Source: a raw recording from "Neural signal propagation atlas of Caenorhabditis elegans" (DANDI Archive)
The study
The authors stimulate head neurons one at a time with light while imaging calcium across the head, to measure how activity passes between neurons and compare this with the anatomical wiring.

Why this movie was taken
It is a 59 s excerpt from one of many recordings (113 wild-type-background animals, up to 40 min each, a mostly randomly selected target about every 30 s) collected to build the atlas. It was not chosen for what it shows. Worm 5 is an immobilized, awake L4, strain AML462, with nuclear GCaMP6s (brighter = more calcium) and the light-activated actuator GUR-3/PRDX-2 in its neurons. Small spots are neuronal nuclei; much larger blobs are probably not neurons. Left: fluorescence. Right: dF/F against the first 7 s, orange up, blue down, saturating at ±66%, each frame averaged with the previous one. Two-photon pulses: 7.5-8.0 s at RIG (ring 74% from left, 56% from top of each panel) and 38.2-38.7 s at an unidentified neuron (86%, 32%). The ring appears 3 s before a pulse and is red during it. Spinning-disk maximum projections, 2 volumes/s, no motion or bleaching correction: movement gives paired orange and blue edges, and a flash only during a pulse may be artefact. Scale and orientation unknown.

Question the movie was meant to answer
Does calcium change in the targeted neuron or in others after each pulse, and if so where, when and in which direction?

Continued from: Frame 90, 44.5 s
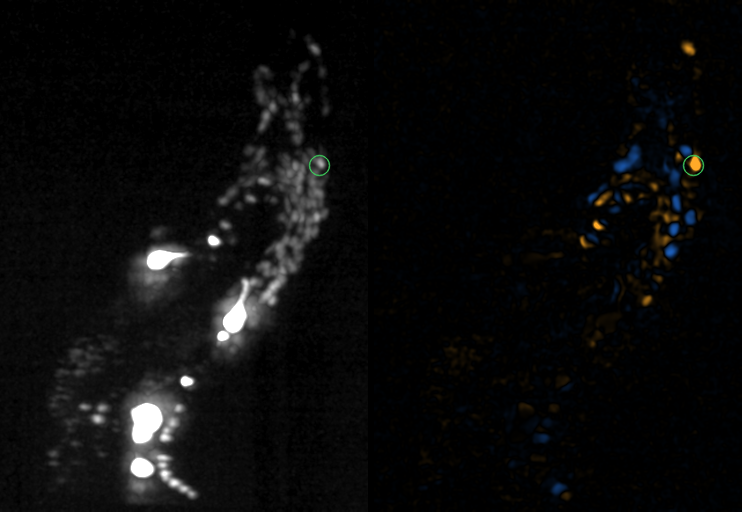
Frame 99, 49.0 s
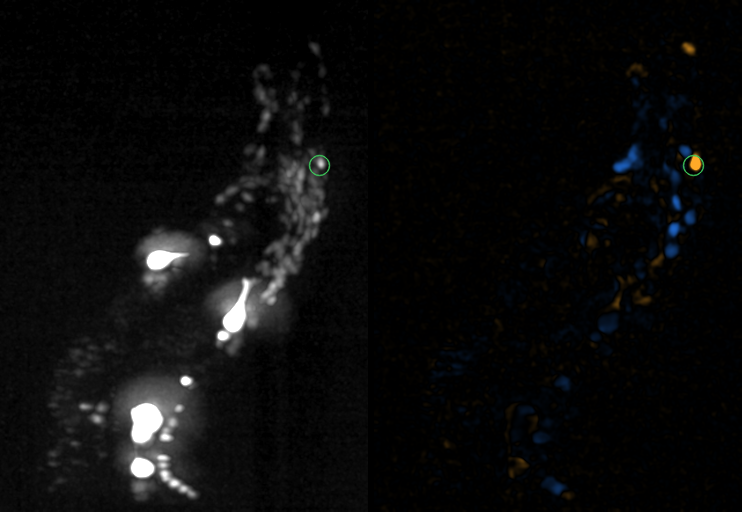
The second target's nuclear calcium keeps climbing, from about 3.5 times its resting brightness at 44.5 s to nearly 5 times at 47.5 to 48.0 s, and is still close to that 10 s after its light ended. The dF/F display is saturated, so this growth shows only in raw fluorescence. The rise far exceeds RIG's, though a dim resting nucleus makes the relative change look larger. Continued calcium entry with slow clearance probably drives it.

The cells raised after RIG's pulse are returning to rest together. RIG is at baseline, its adjoining nucleus is down to about a quarter above it, and the two responders fall to some 20 to 30% above. Two of the dimmed dense-cluster nuclei, including the one on the outer edge, also start to brighten by 47 to 49 s. The other compact losses and the junction patch remain. The partial reversal of both signs suggests a shared network episode ending.

The head settles around 46.0 to 47.0 s, so these changes are not movement. Late gains near RIG at 49.0 s sit beside a loss over the elongated body, suggesting displacement. The sparse-tip nucleus stays raised, and no new partner clearly joins.

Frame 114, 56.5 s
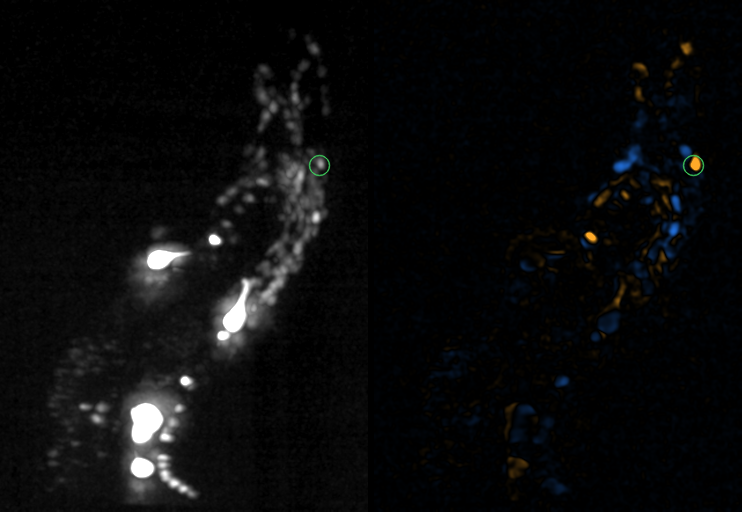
The second target passes its peak in this interval: nuclear calcium is about five times resting brightness at 50 to 51 s, then falls to between three and three and a half times by 56.5 s, 18 s after its light ended. The decline shows in both sets of alternating volumes, so depth sampling does not explain it; calcium clearance now outpaces entry. The display stays saturated and hides it.

The head lies near baseline from 51.5 to 54.0 s. In that lull RIG sits slightly below its starting level and the former responders show little gain, so this group is back at rest. On the outer edge of the dense cluster, the nucleus that had lost over 40% recovers to about 20% below baseline, and another dimmed nucleus further along recovers partly with it. Calcium returning after reduced activity fits this gradual course, and bleaching does not. Other losses and the junction patch persist.

The sparse-tip nucleus stays strong to about 54 s, then weakens. At 49.5 to 50.5 s and again from 56.0 s, paired side-branch gains and losses return, the same local tug recurring rather than recruitment.

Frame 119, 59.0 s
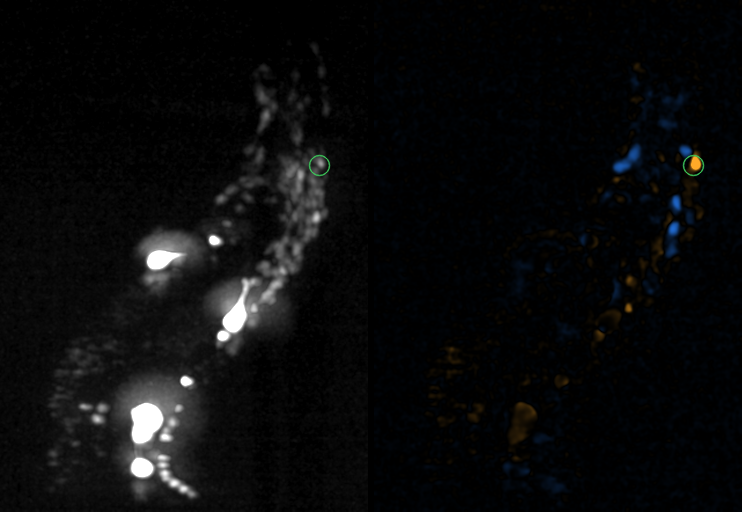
The second target still holds raised nuclear calcium about 20 s after its light ended, at roughly three times resting brightness, but it is recovering: only about half of its peak gain is left. Its compact dF/F signal looks unchanged because the display is saturated. As with RIG, a long elevation followed by slow decline probably reflects prolonged calcium entry plus slow clearance.

The sparse-tip nucleus has faded to near its starting level, in both sets of alternating volumes, so its calcium probably has fallen. It was raised for about 17 s after the second pulse and remains a candidate partner, no more.

RIG itself is slightly below baseline. Late gains nearby accompany gains over the elongated and largest bodies, suggesting displacement rather than renewed firing. The outer-edge nucleus is close to its starting brightness again, whereas other compact losses and the junction patch persist as the side branch settles, so activity there probably remains low. Neither pulse is shown to cause it.

Both targeted neurons thus responded with slow, long rises. Other neurons changed lastingly in both directions after RIG's pulse, but transmission to any partner remains unproven.

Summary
The worm's head neurons signal through synapses, gap junctions and neuropeptides, and nuclear GCaMP6s gives a slowed report of their calcium. GUR-3/PRDX-2 lets light depolarize a chosen cell. RIG, pulsed at 7.5-8.0 s, flashed with the light, then rose from about 8.5 s to a peak some 60-70% above baseline at 13.5 s. It stayed near 50% to about 25 s and declined slowly to baseline by about 45 s. An adjoining nucleus rose from 11 s, peaked only at 26-36 s and faded later, so it is a separate cell. Two nuclei further along the dense cluster rose together from about 10.5 s, held 70-100% and fell from 43 s; a third joined at about 12.5 s. From 12-18 s several dense-cluster nuclei and the side-branch junction patch dimmed in place, by 25-75% in the end.

The second target, pulsed at 38.2-38.7 s, rose from 41 s, reached about five times resting brightness at 48-51 s and had lost about half of that gain by 59 s. The side branch was tugged briefly every 6-8 s from 16 s, producing paired gains and losses.

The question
Partly answered. Calcium rose in both targeted neurons: RIG within about 1-2 s of its light ending (clear by 10 s, strong at 16.5 and 25.5 s), the second target about 2.5 s after (clear at 43 s, still raised at 59.0 s). The delays and durations exclude a flash artefact.

In other neurons calcium changed lastingly in both directions, starting 2-10 s after RIG's pulse. Lasting movement is too small to cause this, and most neighbouring nuclei kept their brightness, so bleaching is not the cause. RIG is a gap-junction-rich hub [PMC11651592], so transmission is plausible, but stray light or a coincident spontaneous change could also explain it. The sparse-tip nucleus rose at about 40 s, after the second pulse but slightly before the target itself. One trial per target cannot prove transmission.

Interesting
1. Both neurons stay raised for 20 s or more after a half-second pulse. Lingering GUR-3/PRDX-2 signalling or the neurons' own sustained depolarization could do this. I am confident of the duration, not its cause. Voltage recording, and pulses in animals lacking the actuator, would separate these.

2. After RIG's rise the ganglia split into raised and lowered sets for about 30 s. The raised cells then returned, and an outer-edge nucleus that had lost over 40% largely recovered by 58 s, while the junction patch and others stayed low. Long-lasting opposite activity is known in other recordings, for example in AVA and RME [PMC13661047], so this may be a network-state change, triggered by RIG or coincident. I am confident that calcium changed and unsure of the link. Identifying the cells and repeating RIG and sham pulses would test it.

3. The side branch jumps at about 16, 22.5, 30.5, 37, 44, 50 and 56.5 s while the large bodies stay still. A rhythmic contraction of nearby muscle or pharynx is my guess, with low confidence in the source. Brightfield imaging of muscle at the same time would decide.

